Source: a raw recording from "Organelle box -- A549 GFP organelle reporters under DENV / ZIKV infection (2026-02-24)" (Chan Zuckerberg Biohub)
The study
Live A549 human lung adenocarcinoma cells, each well carrying one GFP-tagged organelle marker, are imaged every 6 h in uninfected, dengue-virus-infected and Zika-virus-infected wells. With this marker there are 9 dengue, 9 Zika and 17 uninfected fields.

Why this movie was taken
It is one field of the dengue well C4, part of a systematic collection and not chosen for what it shows. Left panel: GFP-tagged ATG101, a marker for autophagosome formation sites. Right panel: label-free phase of the same field, one plane. No channel reports which cells are infected. There are only 4 frames, at 0, 6, 12 and 18 h after the first; filming began a few hours after virus was added, and the dose is not given. Cells can move, divide or detach unseen between frames. Spinning-disk confocal, 0.352 µm per pixel. GFP is a maximum projection that may not span the whole cell depth, reduced in size and shown with gamma 0.7 at fixed contrast; the brightest parts can saturate. Bleaching, drift and focus are not corrected. Fields of one well may overlap and are not independent replicates.

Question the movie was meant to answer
Do the amount and distribution of the ATG101 signal, or the cells' shape and number, change over 18 h in a dengue-infected well, and do they differ from uninfected or Zika-infected wells?

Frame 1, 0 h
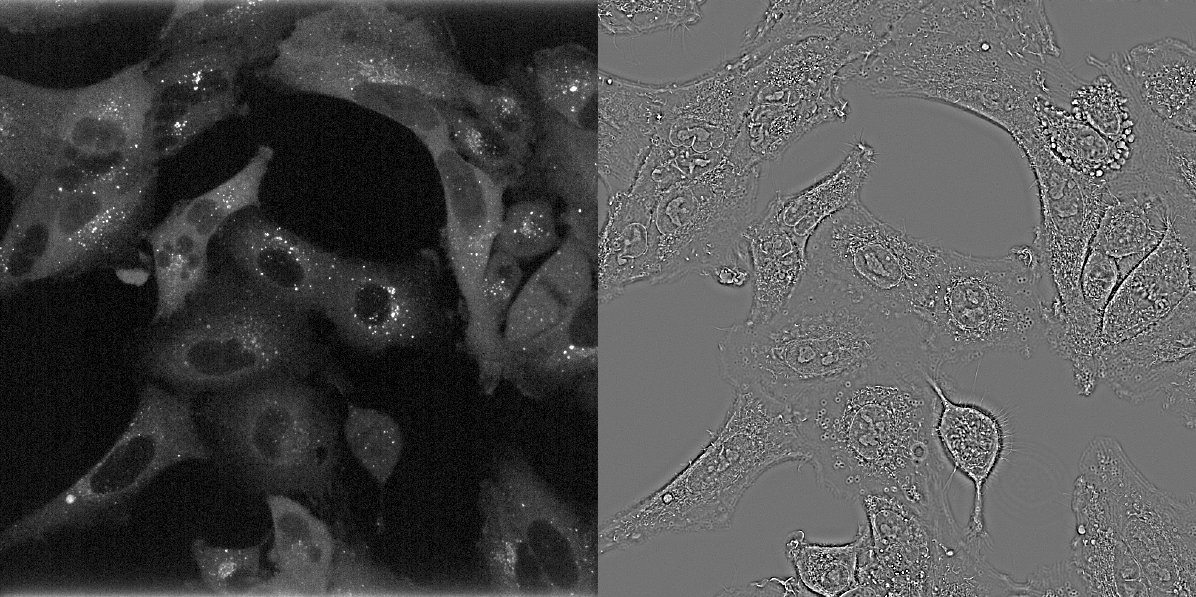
These A549 cells carry GFP on ATG101, which partners ATG13 in the ULK1 initiation complex with ULK1 and FIP200. From other work, most of this complex is cytosolic while mTORC1 is active. Starvation or stress lets it gather at ER-associated sites, where it helps start the phagophore, the membrane that closes into an autophagosome. Dengue replicates in ER invaginations and has been reported to induce and need autophagy, partly to burn stored lipid (PMC3185800), so the experiment asks whether infection alters this early step.

A few hours after virus addition, ATG101 is mainly spread through the cytoplasm and largely excluded from nuclei, while nearly every cell also holds puncta. These cluster beside the nucleus, most strikingly in a cell at the edge of the central gap. They are probably initiation sites, but without a second marker or measured turnover, tagged protein held in aggregates or lysosomes is possible too. Diffuse signal and puncta number differ between neighbours, as uneven expression or basal autophagy could explain.

Most cells are flat and well spread in a subconfluent layer of about 26 nuclei, and the population is cycling: a bright cell at the right edge has no nuclear outline and a bar across its middle that partly excludes ATG101, probably a metaphase plate. Its puncta are small and scattered rather than gathered. One other cell is compact with thin processes and fringing fibres, and two adjoining cells at upper right are packed with refractile vesicles around their nuclei. None of these states identifies infection, so this frame serves as the field's own baseline.

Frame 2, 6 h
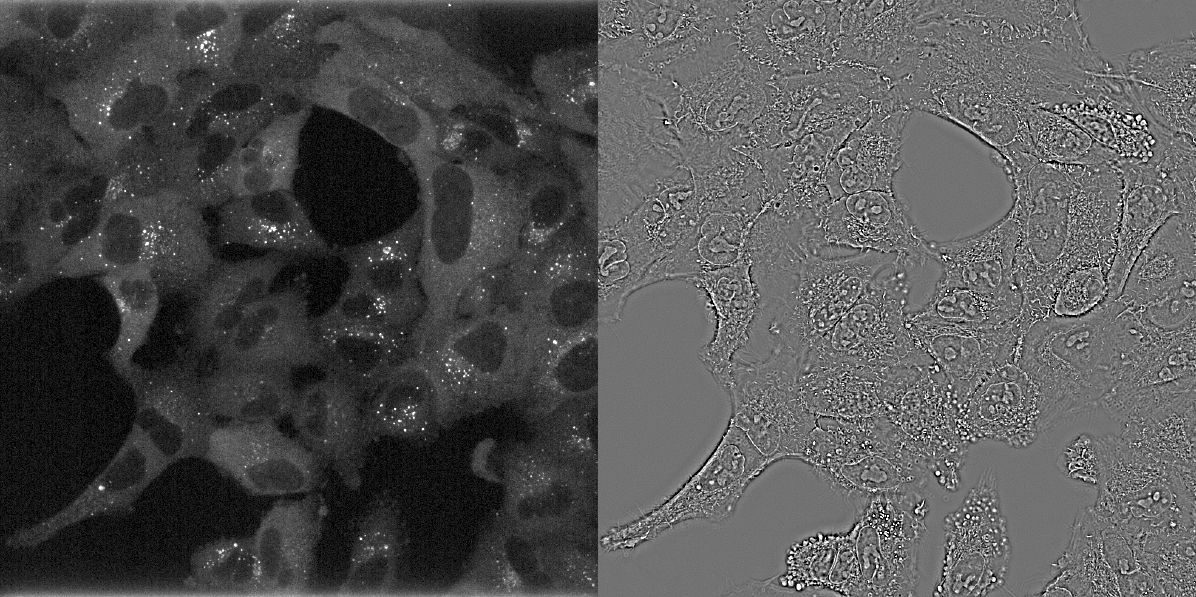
The cells close up their layer over these 6 h, with no sign of widespread virus-induced damage. Neighbours advance into the central gap, which shrinks from about 3,750 to 1,380 µm², and nuclei in the field rise from about 26 to about 42. A549 cells usually need about a day to double, so much of this rise is probably cells migrating in. Division may add to it: the long-tailed cell at lower left had one nucleus and now shows two side by side, although a neighbour could have moved against it. The compact cell with thin processes can no longer be identified; it may have respread, moved away or detached.

ATG101 keeps its basic arrangement, a dim cytoplasmic pool that is weaker in nuclei, with puncta gathered beside the nucleus. Several cells below the gap now hold tight clusters, one with a ring-like structure about 2.5 µm across, while close neighbours have almost none. The ring could be ATG101 around a forming autophagosome or on a swollen vesicle. More clusters here do not mean more initiation: puncta per cell-covered area are unchanged, and per nucleus they are somewhat fewer, so the extra clusters come with the extra cells.

Refractile vesicles still pack cells at upper right and now also fill cells at the lower edge. Crowding, stress or infection could each contribute, so a dengue effect remains unproven.

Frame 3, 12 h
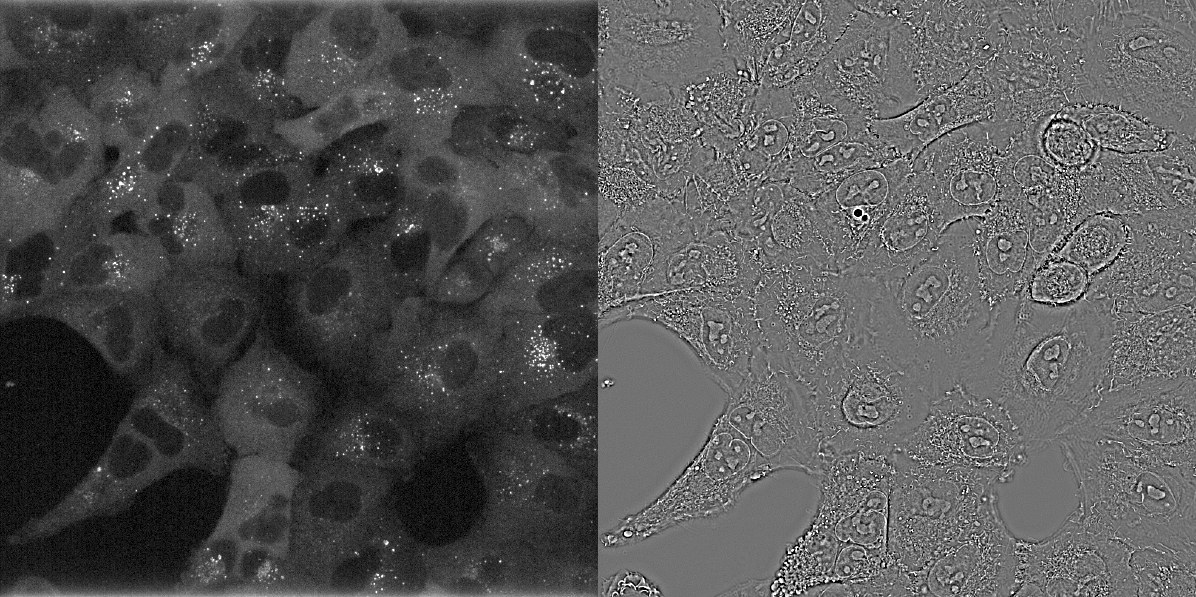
The layer keeps healing. Cells have closed the central gap completely, and the lower-right gap has shrunk from about 1,800 to 700 µm² as flat cells occupy its edge, so most of the population can still spread and migrate; cells now cover about nine tenths of the field, with about 50 nuclei. Two compact cells pressed together on the right each have their own ATG101 cluster. They could be daughters of the compact cell that sat in about the same place at 6 h, or two small cells squeezed by crowding, since mitosis was not caught. A rounded cell above them could be dividing or losing adhesion. It lies against an elongated cell with only a few refractile vesicles, where vesicle-packed cells were before.

ATG101 still forms perinuclear clusters over a diffuse cytoplasmic pool. One cell on the right holds an especially dense cluster, while brighter diffuse cells nearby have few puncta, so total tagged protein does not simply set puncta number. A ring-like structure appears in a cell now near the former gap. It resembles the 6 h ring, but the cell cannot be traced securely. In other work, ATG13 stays at an initiation site for only about 3 min (PMC7138195), so if it is the same ring, a long-lived vesicle or aggregate, or repeated assembly at one place, becomes more likely.

Vesicle-packed cells remain a minority, and no field-wide dengue effect is evident.

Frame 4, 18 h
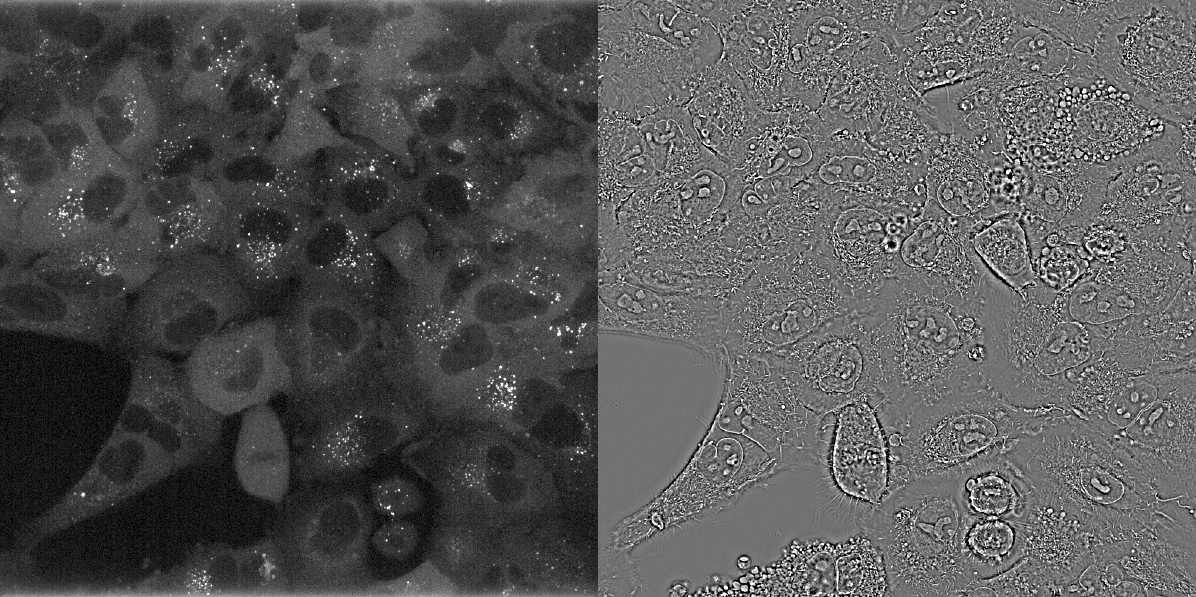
These cells are still proliferating at 18 h. One beside the remaining lower-left gap is in mitosis, probably metaphase: it has rounded up on retraction fibres, a dark plate that excludes ATG101 crosses its middle, and diffuse protein fills the rest with few puncta. Other work finds ATG13 puncta suppressed in mitosis, with CDK1 taking over mTORC1's restraint (PMC7138195), although another study reports that CDK1 phosphorylation of ULK1-ATG13 promotes mitotic autophagy (PMC7282624). Few puncta would fit the first view, but the probable mitotic cell at 0 h kept scattered puncta and this cell's bright neighbour also has fewer than most, so low basal assembly is possible too. Two small round cells in the largely closed lower-right gap touch at a narrow point and are probably new daughters, and both carry puncta.

A dense ATG101 cluster persists in what is probably the same right-hand cell, suggesting a lasting cell-specific state or stable aggregates, since punctum turnover is unresolved. Elsewhere, perinuclear clusters remain uneven, without a field-wide shift: puncta per cell-covered area match those at 12 h to within about a tenth.

Some cells look stressed. Large vesicles pack a cell at upper right and cells at the lower edge. Near where the compact pair sat at 12 h lie a compact angular cell and two refractile bodies about 10–14 µm wide, so members of that pair may have been dying, or one may have survived. Milder vesicle-packed cells also occur in uninfected fields, so this look does not by itself mark dengue infection.

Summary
ATG101 works with ATG13 in the ULK1 complex. In other work, that complex is largely cytosolic until starvation or stress gathers it at ER-linked sites to start an autophagosome. In this field ATG101 keeps one arrangement for 18 h: a diffuse cytoplasmic pool, weak in nuclei, with puncta clustered beside many nuclei. Puncta are probably initiation sites, though aggregates or lysosomal material would look similar.

The layer changes more than the marker. At 0 h flat cells surround a large gap and one cell at the right edge is probably already in metaphase. The gap shrinks to about a third by 6 h and is closed by 12 h. Nuclei rise from about 26 to 42 to 50 and then level off, which is too fast at first for division alone, so cells probably also migrate in. At 18 h a cell beside the remaining lower-left gap is probably in metaphase, and two small round cells in the lower-right gap are probably daughters. The compact pair at 12 h remains ambiguous, because a compact cell and two refractile bodies lie near its place at 18 h. A few cells are packed with refractile vesicles, but most look intact.

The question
The movie answers partly. Cells cover about 67% of the field at 0 h, 81% at 6 h, 91% at 12 h and 93% at 18 h, and most stay spread. Detected puncta rise in total, but per cell-covered area they stay flat, at about 20–22 per 1,000 µm² throughout, and per nucleus they fall from about 22 to 16 in the first 6 h and then hold. So dengue exposure brings no visible rise in ATG101 puncta per cell here, and the diffuse pool stays within about 15%. Infected cells are not identified, and bleaching and focus are uncorrected.

A limited comparison is possible. Three uninfected fields from two wells fill in similarly, but their puncta density falls by about 12–32% over 18 h, and the summed puncta brightness per cell area by about 30–50%. Both measures end within about 10% of their start in this field, in a second dengue field and in one Zika field. That hints that puncta are retained in virus-exposed wells, but with one well per virus and few fields, well differences, focus or crowding could explain it. Dividing cells and some vesicle-packed cells also appear outside this field, the latter in uninfected wells too.

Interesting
1. Brighter diffuse ATG101 only weakly predicts more puncta: the rank correlation between cells is about 0.1–0.4 in each frame. At 18 h the mitotic cell and its bright neighbour both have few. Tagged protein may exceed its partners, or assembly may be regulated cell by cell; rounded cells may also look brighter because they are thicker. The cause is a guess. Segment cells, compare total signal with puncta, and stain endogenous ATG13 and FIP200.

2. Some ATG101 bodies may be long-lived. A dense right-hand cluster appears at 12 and 18 h, and the long-tailed cell at lower left holds a bright spot in all four frames, whereas ATG13 is reported to stay at an initiation site for only about 3 min (PMC7138195). The probable metaphase cell at 0 h also keeps scattered puncta, at a stage when new initiation is reported to be repressed. Stable aggregates or repeated initiation at one place would both fit the lasting spots. Identity across 6 h gaps is uncertain. Image every 10–30 s, photobleach the spots, and add WIPI2, LC3 and a lysosome marker.

3. Vesicle-packed cells carry puncta, but most vesicles have no obvious ATG101 rim, so they may be lipid droplets or swollen endolysosomes rather than forming autophagosomes. Dengue-induced autophagy has been reported to deplete lipid droplets (PMC3185800), so if they are droplets, their build-up would not be the expected result. Confidence is low. Stain lipid, LAMP1 and dengue NS3, and count such cells across all wells.

